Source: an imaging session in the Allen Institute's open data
# Almost within reach: what motor cortex did while a mouse kept missing its reward

One neuron in this mouse's motor cortex was wired to a water port and could draw it towards the mouth. For most of the session it did the job badly, and 56 of 93 trials ended with the port stranded somewhere along its track. Those failures exposed a second neuron, which had no control over the port. It fired for seconds on end when the port stopped about a millimetre short of the reward position. It was quiet when the port was further off, and quiet again once the port had arrived and the mouse had drunk.

That cell marks the middle of three conditions through which the local circuit moved. With the port far away, the active cells were largely those active at rest. With the port almost in reach, several of them gave way to the near-miss cell. After water, nearly all of them shut down and another set took over. These switches were much more dependable than the one cell on which the reward depended.

## The circuit and the experiment

The cells are excitatory neurons 125 µm below the surface of primary motor cortex, in upper layer 2/3. This layer combines input from sensory cortex, frontal cortex and thalamus, and feeds the deeper neurons that send commands to the brainstem and spinal cord. The mouse was a head-fixed male, nearly a year old, whose excitatory cells made the slow calcium indicator GCaMP6s. Twenty cells chosen by the experimenter were followed at 19 images per second, through four minutes of rest and 22 minutes of task. "Signal" below means the percentage rise in a cell's fluorescence above its quiet baseline, a blurred measure of firing.

Each trial began with the port withdrawing and a start cue. Whenever one cell, the conditioned cell, grew brighter than a threshold, the port advanced in steps of about 0.7 mm. Nine steps within ten seconds brought it to the reward position, where a lick released water. After a failure the port stayed where it was, typically for four to five seconds. No new trial began until the conditioned cell was quiet. Mice usually improve at this task within tens of trials, through changes concentrated in the conditioned cell and few others (Daie et al., 2026, preprint). This mouse's training history is not recorded, but it typically licked within 0.1 s of the port's arrival, which suggests it knew the apparatus.

Two features set the session apart. First, the threshold lay close enough to the measurement noise that single-frame flickers moved the port. On failed trials, 78% of steps came outside any detectable burst of the conditioned cell. Where the port stalled was therefore largely a matter of chance, which makes it a fair test stimulus for the other cells. Second, the rig logged 1.1–4.5 s of blue-light photostimulation (typically 2.5 s) after every trial, won or lost. Its target is undocumented. It activated no cell reliably on failed trials, but suppression or slower effects cannot be excluded.

## One cell fires when the port stops just short

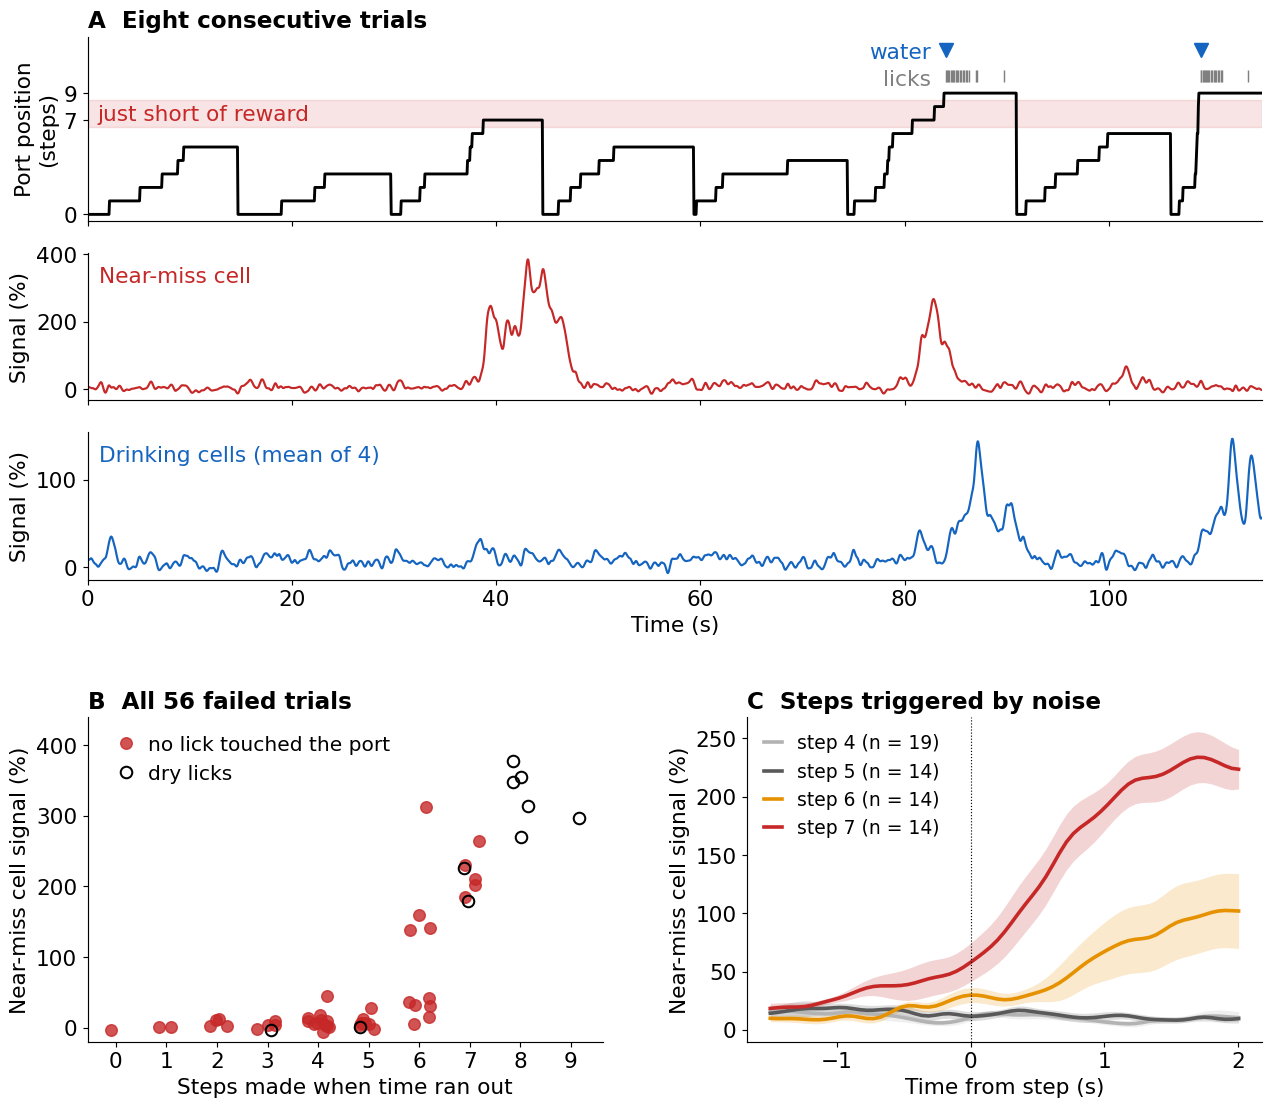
The near-miss cell had a sharp boundary (panels A and B). In the three seconds after time ran out, its signal averaged 7% on the 33 failures with five steps or fewer, and never exceeded 44%. On the 13 failures with seven steps or more, which left the port within about 1.2 mm of the reward position, it averaged 266% and was never below 179%. Six steps was the borderline, with a signal above 100% on four of ten trials. The rank correlation with step count was 0.82. In 10,000 shuffles of the trials, none of the 20 cells exceeded 0.61.

The port drove the cell. When noise triggered a seventh step and the port then paused, the signal rose on all 14 occasions, from 33% to 199% on average (panel C). Fourth and fifth steps, made by the same motor over the same distance, did nothing. The response was present on the first near miss of the day and was sustained: on a typical near miss the signal spent 7.7 s above 100%, fading after the port withdrew.

Successful trials gave an independent check. On the eight in which the port lingered for more than a second over its last two steps, the signal had reached 199% by the time of reward. On the 29 in which it swept through, the signal was 46%.

Nearness alone does not explain the cell. After drinking, with the port parked closer still, its signal averaged only 8%. Its boundary lay about at the limit of the tongue, and the mouse licked the dry port on eight of the 13 near misses. Yet contact was not needed, since the other five gave signals of 185–264%. Its condition is a port that is close and has not yet paid.

The likeliest source is touch, passed through a circuit that prepares or makes an attempt to reach the port. In the published task, a pole on the port signals its approach to the whiskers (Daie et al., 2026). The delay from step to strong response varied from 0.2 to 1.6 s (median 0.6 s), which suits a change in the animal's behaviour better than a fixed sensory relay. Tongue movements that fell short, or straining of the jaw or paws, would have gone undetected, so the cell may encode effort as well as or instead of expectation. A loose parallel exists in higher visual cortex, where responses to a brain-controlled cursor are boosted most as it nears its target (Clancy and Mrsic-Flogel, 2021).

## Drinking silences most of the cells

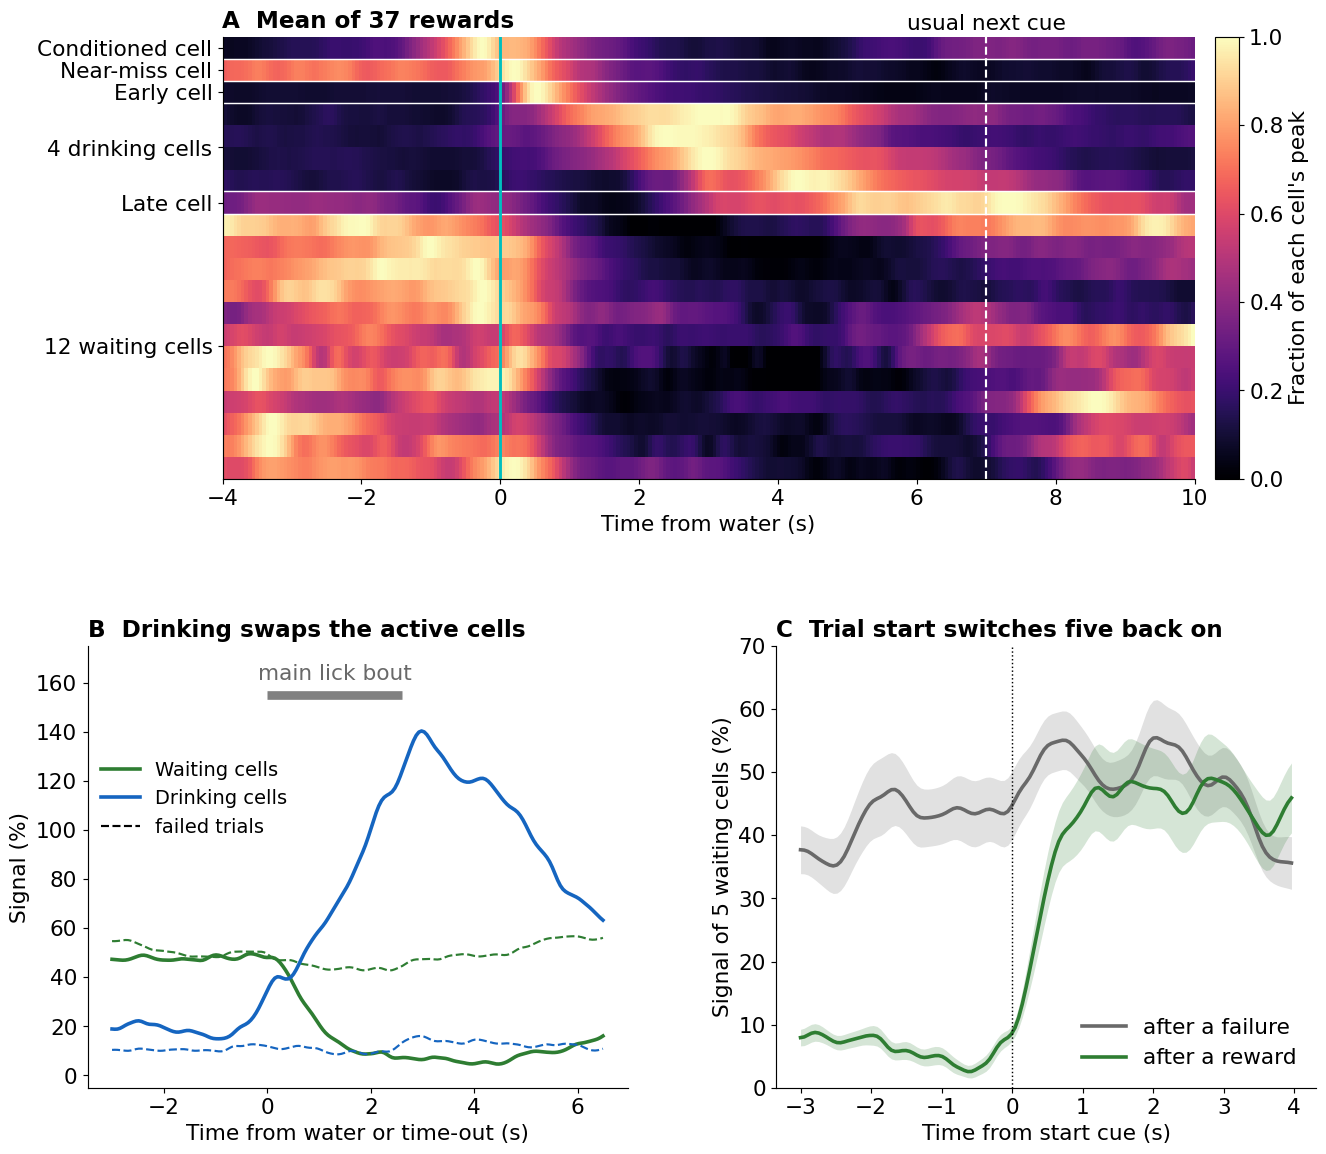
Twelve of the 20 cells, called waiting cells here, were active during trials and fell nearly silent after water (panels A and B). Their mean signal dropped from 48% before reward to 8% two to five seconds after it. The group fell on all 37 rewards, and half the fall was over in 0.8 s. Given the slow indicator, firing must have dropped almost as soon as drinking began. At the matching time after failures, the same cells stood at 49%. Each of the twelve was lower after water than at arbitrary times, and nine were also individually lower than after failures.

Much of this shutdown needed no water. On near misses the waiting cells averaged 21% (17% with dry licks, 27% without), against 56% when the port stalled far away. Three of the busiest carried most of the difference, falling from 95% to 18%. Once, the port arrived an instant too late and the mouse licked it 17 times for nothing. The waiting cells fell to 4%, as low as after water. Their retreat may therefore follow reaching and licking rather than reward or its prospect.

The brain did shift about 3 µm in depth during drinking, which could dim a cell artificially. But similar shifts occurred while the port was far away, and the waiting cells then kept a signal of 42%, against 7% after water. Shared background fluorescence cannot be the cause either, because other cells brightened at the same moment.

Two mechanisms are plausible. Local inhibitory neurons recruited by licking could suppress the waiting cells, and interneurons in motor cortex are known to respond to rewards and their cues (Lee et al., 2022). Alternatively, the waiting cells may follow postures and small movements that stop when the mouse turns to the port, and simply lose their input. Neither inhibitory cells nor limbs were measured here.

## Six cells take over in a relay that outlasts the main lick bout

Into that silence came an ordered succession. An early cell fired first, on every reward, and peaked at about 520% half a second after the water. It had fallen to half by 1.3 s, although licking continued at seven licks per second for a median of 2.6 s. It kept time with the port's arrival and the water rather than the first lick. On eight rewards where licking began 0.4–1.4 s early, its peak still came about 0.4 s after the water. It also largely ignored 17 fresh lick bouts made after drinking.

Four drinking cells followed, reaching half their peaks at about 0.8, 1.3, 1.7 and 2.8 s. Their mean signal rose from 20% to 122%. The first three overlapped heavily, while the fourth typically began 0.7 s after the main lick bout ended. A less reliable late cell dipped during licking, rose at about the same time as the fourth and peaked last, near 7 s. The blue light came on 2.3 s after water, but the same light did not recruit these cells after failures.

Licks without water separated the stages. In nine dry bouts at a stalled port, the early cell responded erratically but averaged 257% over the first second or so, compared with 430% after water. The drinking cells reached only 27%. Dry bouts were short, however, so this does not prove that the drinking cells sense water. In the one long dry bout they rose to 51%, level with their weakest rewarded response.

Licking resumed or ran on beyond the third second on 27 of the 37 rewards, but the altered state did not depend on it. On the other ten, the drinking cells still stood at 79% in the sixth second, and the waiting cells at 11%. The relay probably follows the successive acts of consumption: meeting the port with the tongue, lapping, then swallowing and mouth movements. Nothing here shows that one cell drives the next.

## The next trial switches some cells back on

Five of the waiting cells were restarted by the beginning of the next trial (panel C above). After a reward, their signal jumped from 6% to 46%, and the strongest responder was halfway up within about a third of a second. After a failure they were already active and moved only from 45% to 53%, with the strongest responder making about a quarter of its usual jump. The response thus depended on what had gone before, although the port also withdrew further after a reward.

This was more than recovery with time. The next trial usually began seven seconds after water, but on five occasions it was delayed to between 10 and 21 s. The five cells stayed quiet through the extra wait, and on four of those occasions they jumped when the trial finally started.

The cue coincides with the port's withdrawal, so either could be the trigger. In both cases the probable mechanism is a reset: a sensory event ends the consumption state and returns these cells to their usual level. The other seven waiting cells showed little or no response to trial start. Their clearest relation to the task is that they stop.

## Waiting resembles rest, and drinking does not

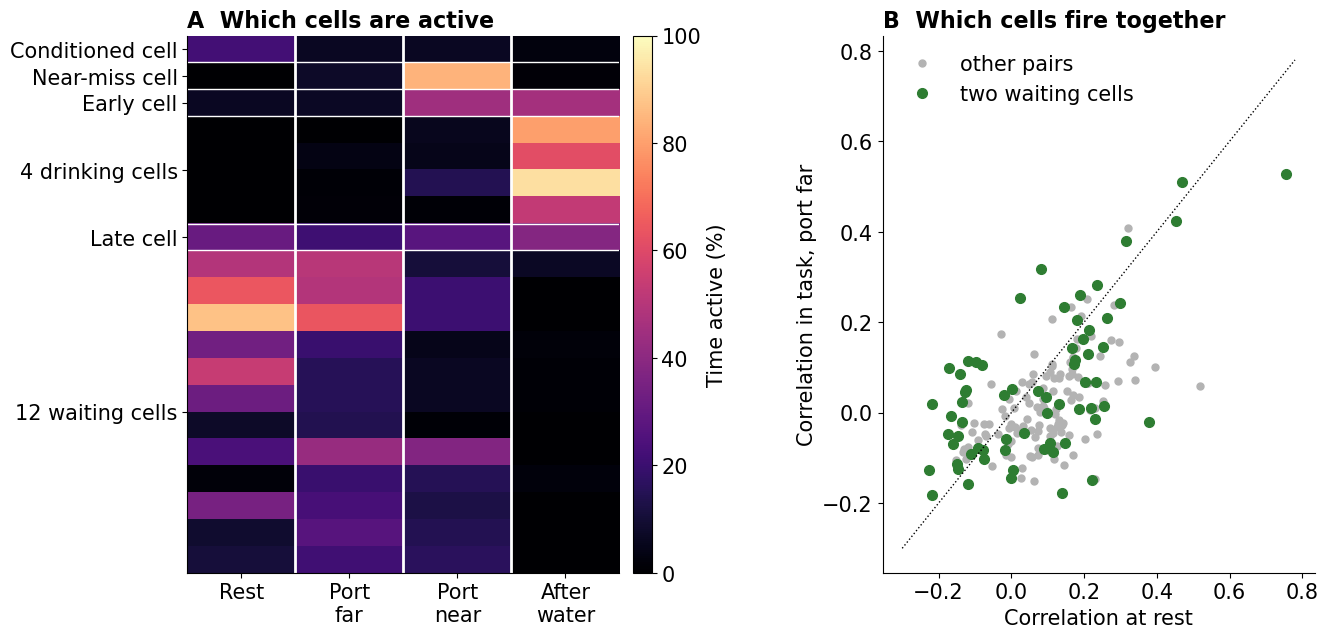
The cells active during the rest period were mostly the ones active while the port was far away (panel A, where active means a signal above 60%). Across the 20 cells, mean activity at rest correlated at 0.81 with mean activity during that part of the task. Its correlation with activity after water was −0.45.

The same cells also fired together in both settings (panel B). Across 190 pairs, correlations at rest predicted correlations during waiting at 0.57, where shuffled cell identities never exceeded 0.35. One trio stood out, with mutual correlations of 0.44–0.74 at rest and 0.44–0.54 in the task. All three were among the five cells restarted by a new trial. The trial start thus recruits a group that already fires together without any cue, probably because its members share input or excite one another.

Five cells took almost no part in spontaneous activity. The four drinking cells and the near-miss cell were each active for less than 0.5% of the rest period. In their preferred conditions they were active 53–94% of the time. Four minutes of rest contained no visible rehearsal of drinking, and a survey made at rest would have listed a quarter of this sample as silent. These cells apparently need an input that arrives only when the mouse is dealing with the port.

## The conditioned cell went quiet when it was needed

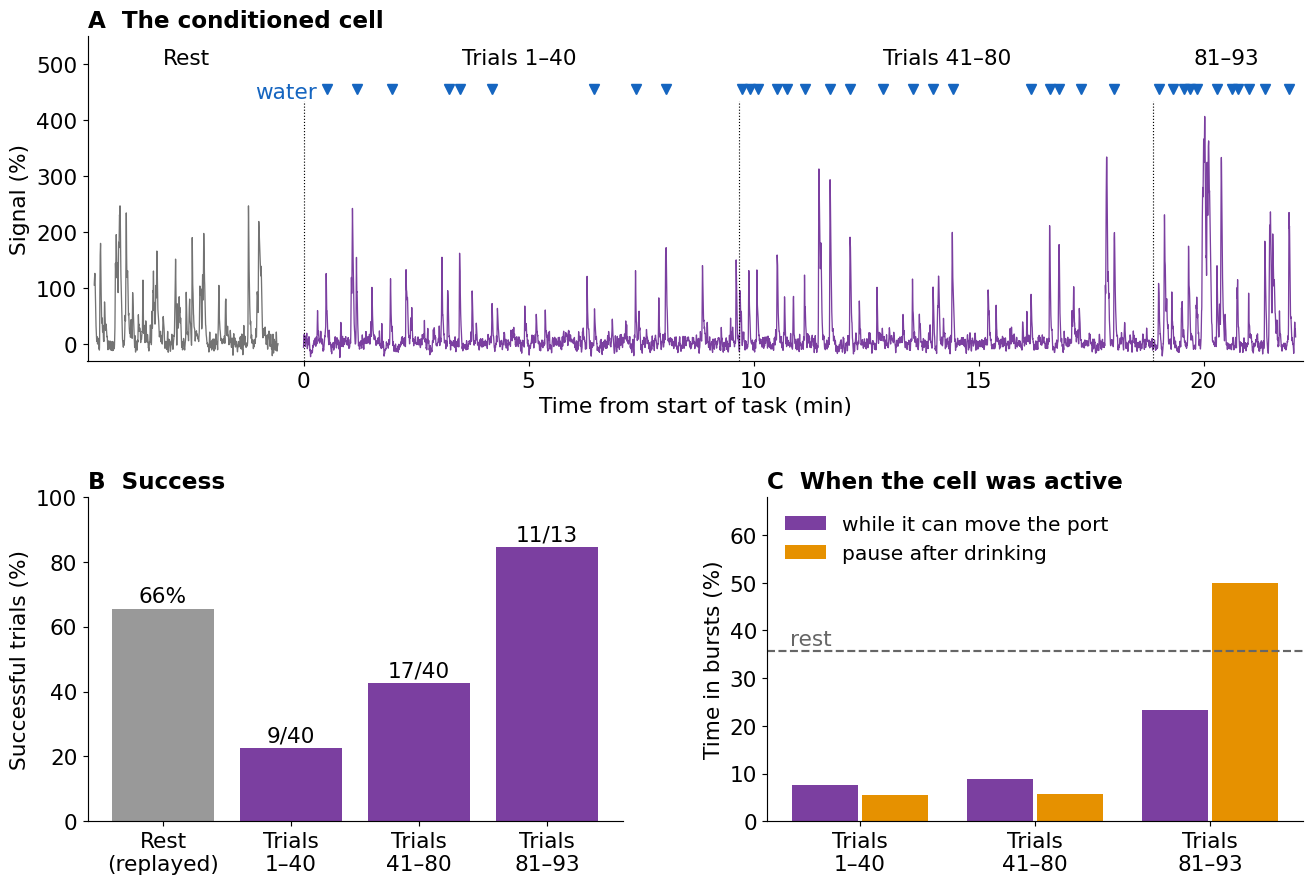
At rest the conditioned cell produced 5.9 bursts per minute, and these, with their decay, filled 36% of the time. Over the first 40 trials it produced 3.5 per minute, filling 11% (panel A). Had its resting activity been driving the port, it would have won about 66% of trials, according to a simulation of the port that reproduces 97% of the real outcomes. The cell actually won 9 of the first 40 (panel B). Its activity was already declining during rest, so the task may not be the whole cause, but even the last resting minute would have won 47%.

Success then rose to 17 of the next 40 trials and 11 of the last 13. The final run was picked out after the fact, but shuffled trial orders produced so marked a change only 0.3% of the time. The cell's baseline also brightened by 9%, making noise steps easier. That drift accounts for only one to three of the late successes. Every success involved a real burst, and bursts came to fill 23% of the time in which the port could move, up from 8% (panel C).

Calling this learned control would go too far. In the last 13 trials the cell's bursts came at 5.7 per minute and filled 36% of the time, which is simply its resting level. They showed no useful timing to the cue, since ten-second windows placed anywhere in that stretch would have won 83% of trials. And 74% of the late burst signal came in the pause after drinking, which by then took up 43% of the time. Most of that belonged to four long episodes, which earned nothing and themselves prolonged the pause.

In the published task, learning raises the cell's activity just before reward, and that activity lingers afterwards (Daie et al., 2026). These episodes were instead fresh bursts, starting three to seven seconds after water. Reward may have strengthened the cell's inputs without yet tying them to the trial. Equally, a change in arousal or posture may have restored its resting drive, and the brain did settle about 2 µm sideways early in the final run. The session ended about three minutes into the improvement, too soon to tell. The cell was only weakly coupled to any of the others during waiting (correlations of 0.15 at most), so none of the recorded groups offered an obvious handle on it.

## Drinking grew briefer, but the shutdown held

From the first twelve rewards to the last twelve, the main lick bout shortened from 3.0 to 2.4 s. The strongest drinking cell reached the same peak brightness throughout but faded sooner. Its signal two to five seconds after water fell from 227% to 154%, or to 184% when its own brightening baseline is discounted. The late cell went the other way, from 45% to 114%, though its growth could not be separated from the closer spacing of late rewards. No other cell changed reliably once the number of cells tested was taken into account. The waiting cells were silenced about as deeply at the end as at the start, to 8% against 6%.

The unchanged peak argues against fading of the indicator. Declining thirst, with a briefer bout of consumption, is the simplest guess.

## What this session suggests

These are 20 hand-picked cells in one mouse, and the near-miss cell is a single neuron, so the proportions are no census of motor cortex. Within this sample, the port's position and the act of drinking set which cells were likely to be active, though they explained little of the waiting cells' individual bursts.

That has a possible consequence for learning, offered as a guess. Water arrives just as most of the cells that were active beforehand fall silent and a different set begins to fire. A synapse that is to be credited for the reward must carry some trace across that switch. A cell that signals "almost there" could provide earlier and more frequent feedback than the water does, including on trials that fail. Whether the circuit uses it that way remains to be tested.

